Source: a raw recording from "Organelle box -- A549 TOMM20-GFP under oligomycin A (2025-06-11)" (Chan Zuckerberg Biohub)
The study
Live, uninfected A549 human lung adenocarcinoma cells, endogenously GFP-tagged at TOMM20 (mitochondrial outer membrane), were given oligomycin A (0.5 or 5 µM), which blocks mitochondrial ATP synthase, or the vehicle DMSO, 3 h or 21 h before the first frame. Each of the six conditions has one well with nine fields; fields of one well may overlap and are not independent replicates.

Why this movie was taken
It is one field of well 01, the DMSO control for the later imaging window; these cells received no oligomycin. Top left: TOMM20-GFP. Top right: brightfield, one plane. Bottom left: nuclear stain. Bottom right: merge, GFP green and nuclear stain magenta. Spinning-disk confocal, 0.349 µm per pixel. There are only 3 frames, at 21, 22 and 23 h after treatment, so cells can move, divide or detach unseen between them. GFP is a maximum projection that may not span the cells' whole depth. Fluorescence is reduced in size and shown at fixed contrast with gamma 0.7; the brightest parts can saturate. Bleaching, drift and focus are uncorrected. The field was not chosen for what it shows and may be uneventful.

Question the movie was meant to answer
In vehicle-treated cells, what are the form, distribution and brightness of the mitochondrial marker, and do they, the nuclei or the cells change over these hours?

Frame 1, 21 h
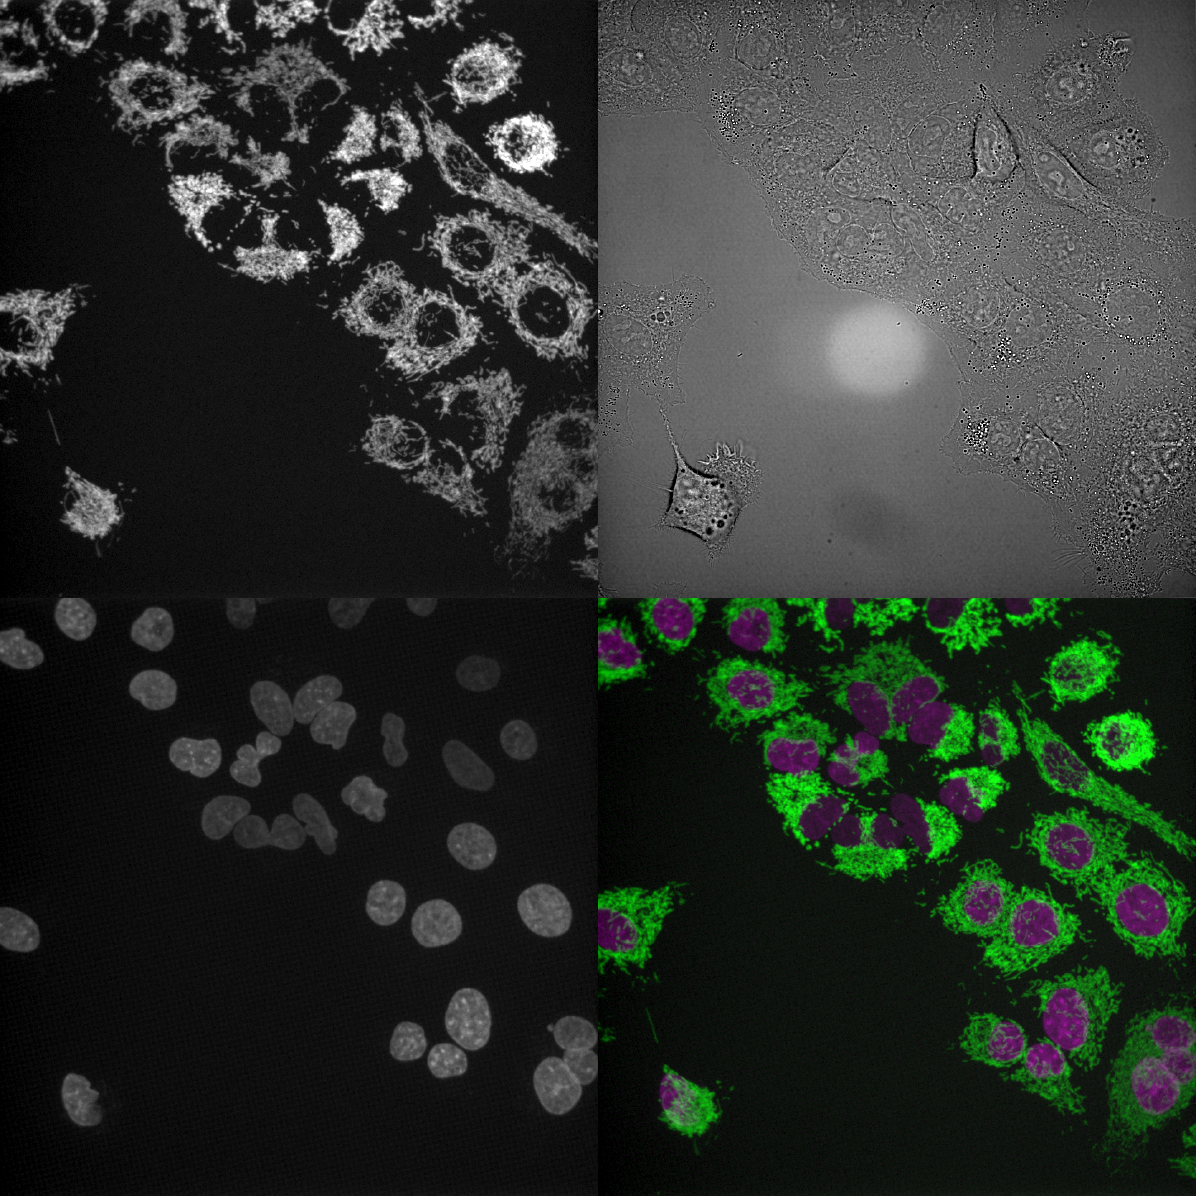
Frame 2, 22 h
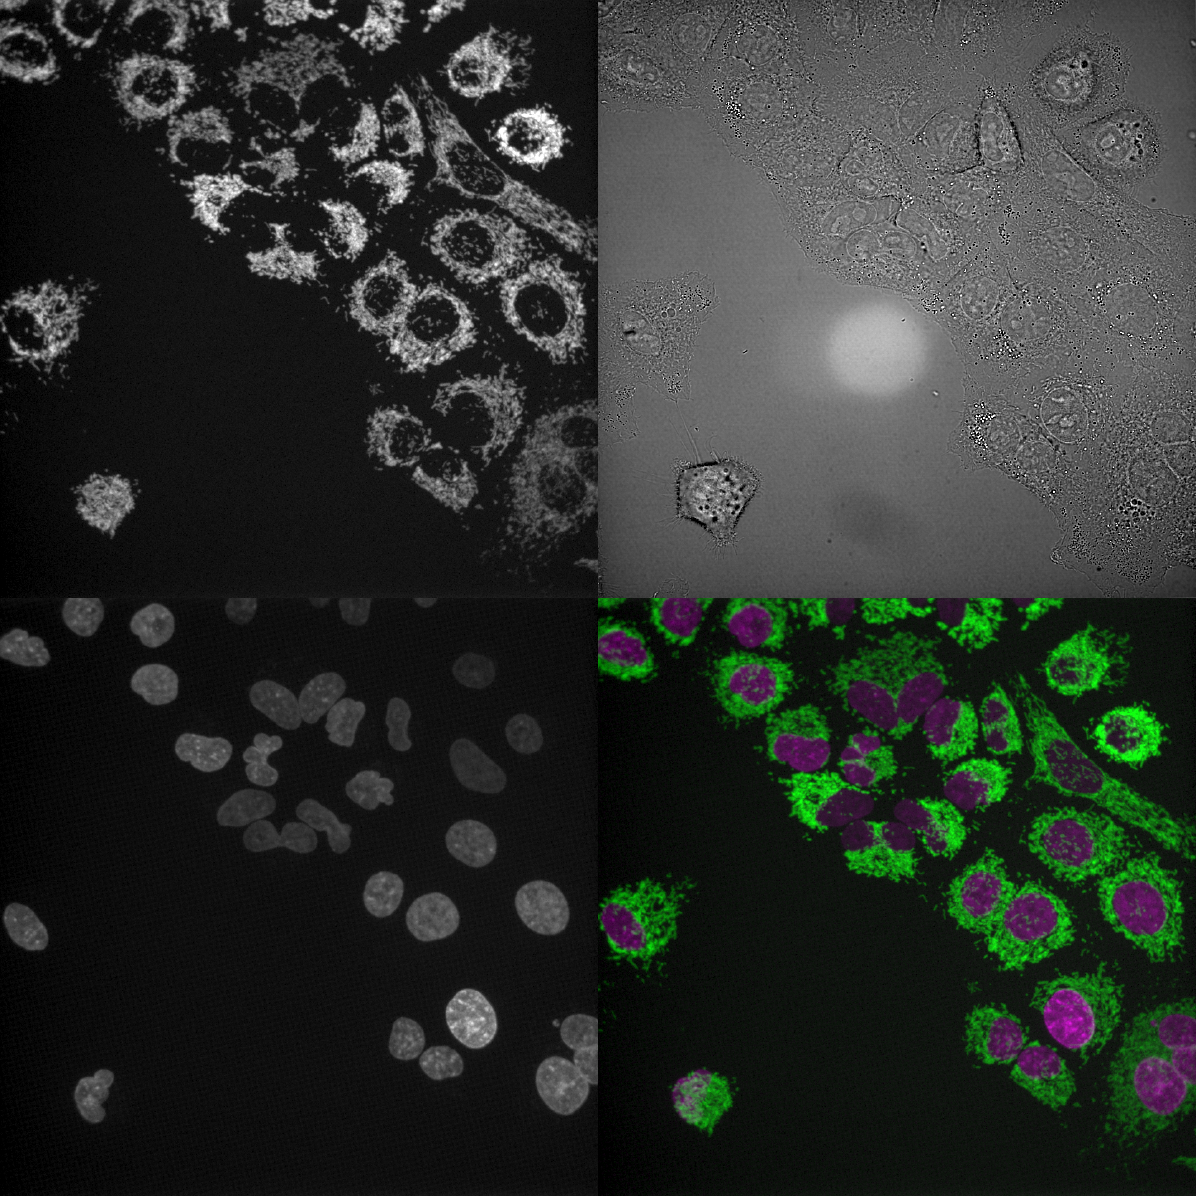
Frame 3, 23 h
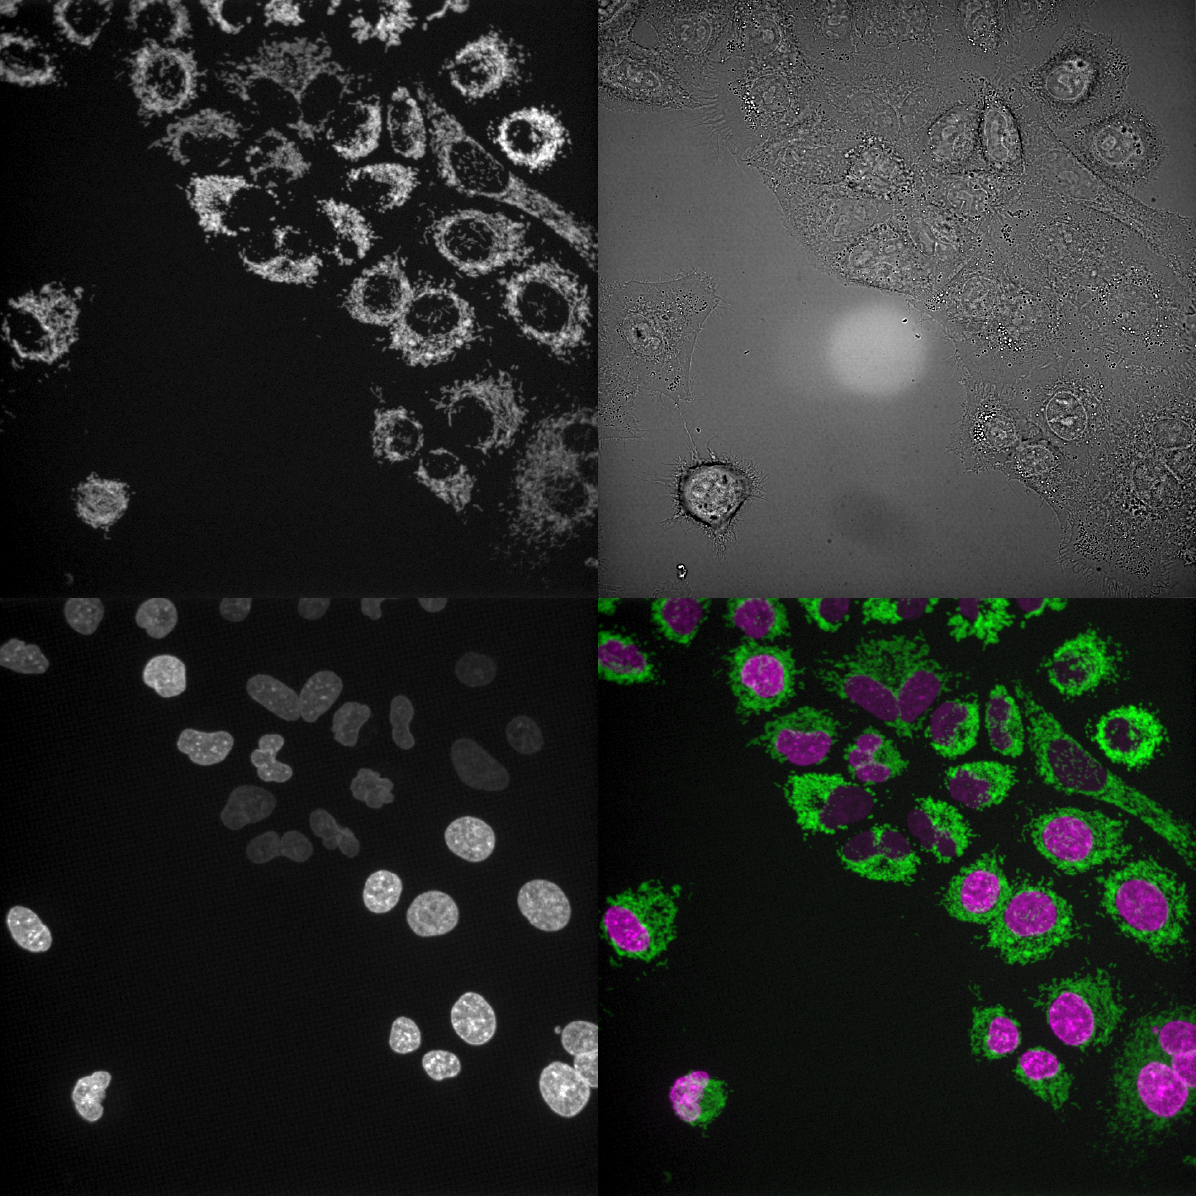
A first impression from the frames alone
Nuclear stain splits neighbouring control cells into rising and non-rising groups within an hour. Seen: at 23 h many nuclei are two- to threefold brighter, while a contiguous patch of cells stays dim or fades. The boundary runs through the ring: its lobed-nucleus cell and a left-hand neighbour brighten while cells beside them do not. The dim ring cells also border the gap, so exposure at a free edge does not explain the split, and uneven illumination is unlikely when adjacent cells differ. Established: the change is too fast and widespread for DNA replication, and efflux of some DNA dyes varies among A549 cells. Inference: the dim cells may share a heritable or contact-dependent state of dye export, uptake or chromatin access, possibly as a clone, with a loss of dye exclusion in the others. No other field here tests this.

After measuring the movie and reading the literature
Nuclear dye surges in some control cells
In untreated lung cancer cells filmed live, the DNA dye brightened about two- to threefold within roughly an hour in 12 of 29 nuclei, mostly ones that already held more dye, and similar surges appear in all five other movies opened, perhaps because stressed cells stop keeping the dye out, a cause these films cannot test.

The cause cannot be tested here: no well was imaged once only, the dye is unnamed, and no inhibitor was used. What is seen is solid. Between 21 and 23 h, 12 of 29 hand-followed nuclei in this vehicle-treated field brightened 1.8- to 3.5-fold, four rose slightly and eight faded. Nine of the 12 had not risen by 22 h. Integrated stain rises too, background is stable, saturation negligible, and edge sharpness changes equally in both groups.

Could processing produce it? Scaling is fixed, and neighbours behave oppositely. The record does not say how the nuclear channel was projected; rounding nuclei could brighten in a projection. That may contribute in well 03, where brightening accompanies shrinkage (rho -0.39, p 0.04), but main-movie risers keep their area (1.02).

The split largely follows stain already present: 11 of 15 nuclei starting above 140 units surged, against 1 of 14 below. After accounting for this, neighbours are no longer alike, so a clone or contact rule for the surge is unnecessary in this field. Starting stain is patchy, and a clone could explain that. However, this predictor fails to replicate: not significant in two sister fields or wells 04 and 05, reversed in well 03.

The surge itself repeats in all five other movies, spanning four wells and both vehicle wells, so oligomycin is not required. In four movies with enough risers, final stain is similar (medians 342-378) and depends weakly on starting stain (slopes 0.08-0.46). Convergence is incomplete, and one small field diverged. Integrated stain tracks nuclear area better afterwards only in the main movie.

I infer loss of dye exclusion, about 60% likely. A549 cells retain Hoechst to graded extents through ABCG2 (PMC5113006), and ATP loss abolishes exclusion in other lines (PMC3206937). Imaging stress is a plausible trigger: mitochondrial-marker area falls in six of six movies, partly through bleaching, and cells round in wells 03-05. Against it, damage scores do not separate main-movie risers from others, and GFP loss correlates with brightening in one of six movies. Slow passive loading is the main rival.

Nothing is published with this record. Beyond PMC5113006, what is left is watching the same adherent cells change stain state unevenly, without an added inhibitor. The practical lesson is caution: nuclear intensity in these six movies should not be read as DNA content or drug effect. Wells imaged once, with and without Ko143, would decide.

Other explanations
1. Passive continued loading at unequal rates (about 20%). For: common final level; well 03 shows a slow rise in the first interval (median 1.16). Against: 9 of 12 main risers were flat or lower before rising; some nuclei fall.
2. Light-driven dye photochemistry or greater chromatin access (about 10%). For: nuclear texture increases with intensity; Hoechst 33258 photoconverts (PMC4246133, abstract only). Against: that abstract describes bleaching plus a green-emitting form, not a brighter blue channel.
3. Heritable or contact-dependent state as cause of the surge (about 10%). For: residual clustering in wells 03 and 04 (p about 0.03 each, uncorrected); starting stain clustered in the main field and, less, wells 03 and 05. Against: no residual clustering in any of three well-01 fields; A549 clones regenerate both stain classes (PMC5113006). As source of starting patchiness it remains open.
4. Nuclear compaction or rounding raising a projected intensity: a contributor outside the main movie (well 03: ratio vs area change rho -0.39, p 0.04), but not sufficient: median integrated stain still rises 1.46-, 1.96- and 2.28-fold in wells 03, 04, 05, and main risers do not shrink (area ratio 1.02).
5. Focus, lamp or display error (<3%); DNA replication (<1%, up to 3.5-fold in two hours); oligomycin as required cause is excluded because all four DMSO movies in two wells show surges.

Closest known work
Nearest: PMC5113006 (opened). Same: A549 cells differ in a graded way in Hoechst retention, and ABCG2 inhibition shifts the population brighter; expanded high- and low-ABCG2 cells both regenerate both stain classes. Differs: flow cytometry with an inhibitor; it states that one cell could not be followed in both conditions. What is left as new: following the same adherent cells from low to high stain without an added inhibitor, uneven between neighbours.
PMC3206937 (opened): 3-bromopyruvate suppresses ATP and abolishes Hoechst 33342 exclusion. Same: energy failure raises retention. Differs: other cell lines, flow cytometry.
PMC6123973 (opened): live Hoechst signal fluctuates through variable efflux; dye and UV are toxic. Differs: H322 cells, marginal changes after saturation.
PMC11468280 (opened): reviews Hoechst phototoxicity and finds none at very low dose. PMC3599614 (opened): neurons stay viable 6 h with Hoechst.
PMC7948979 (abstract only): calcium-triggered rapid Hoechst 33258 uptake in cervical cancer cells, an alternative route. PMC2234429 (abstract only): A549 side population.

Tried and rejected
Automatic tracking lost edge and touching nuclei, so main positions were redone by hand. Mitochondrial skeleton length did not separate groups (p 0.32). Integrated stain against area as a DNA-content test worked only in the main movie. Starting stain as a general predictor was rejected: significant in 1 of 6 movies in the claimed direction, reversed in 1 of 6 (ratio >1.5). Ceiling test by log-log slope is consistent in four movies but has wide intervals and uses risers selected by fold-change, which itself favours low starters. A clone rule for the surge was not supported in well 01.

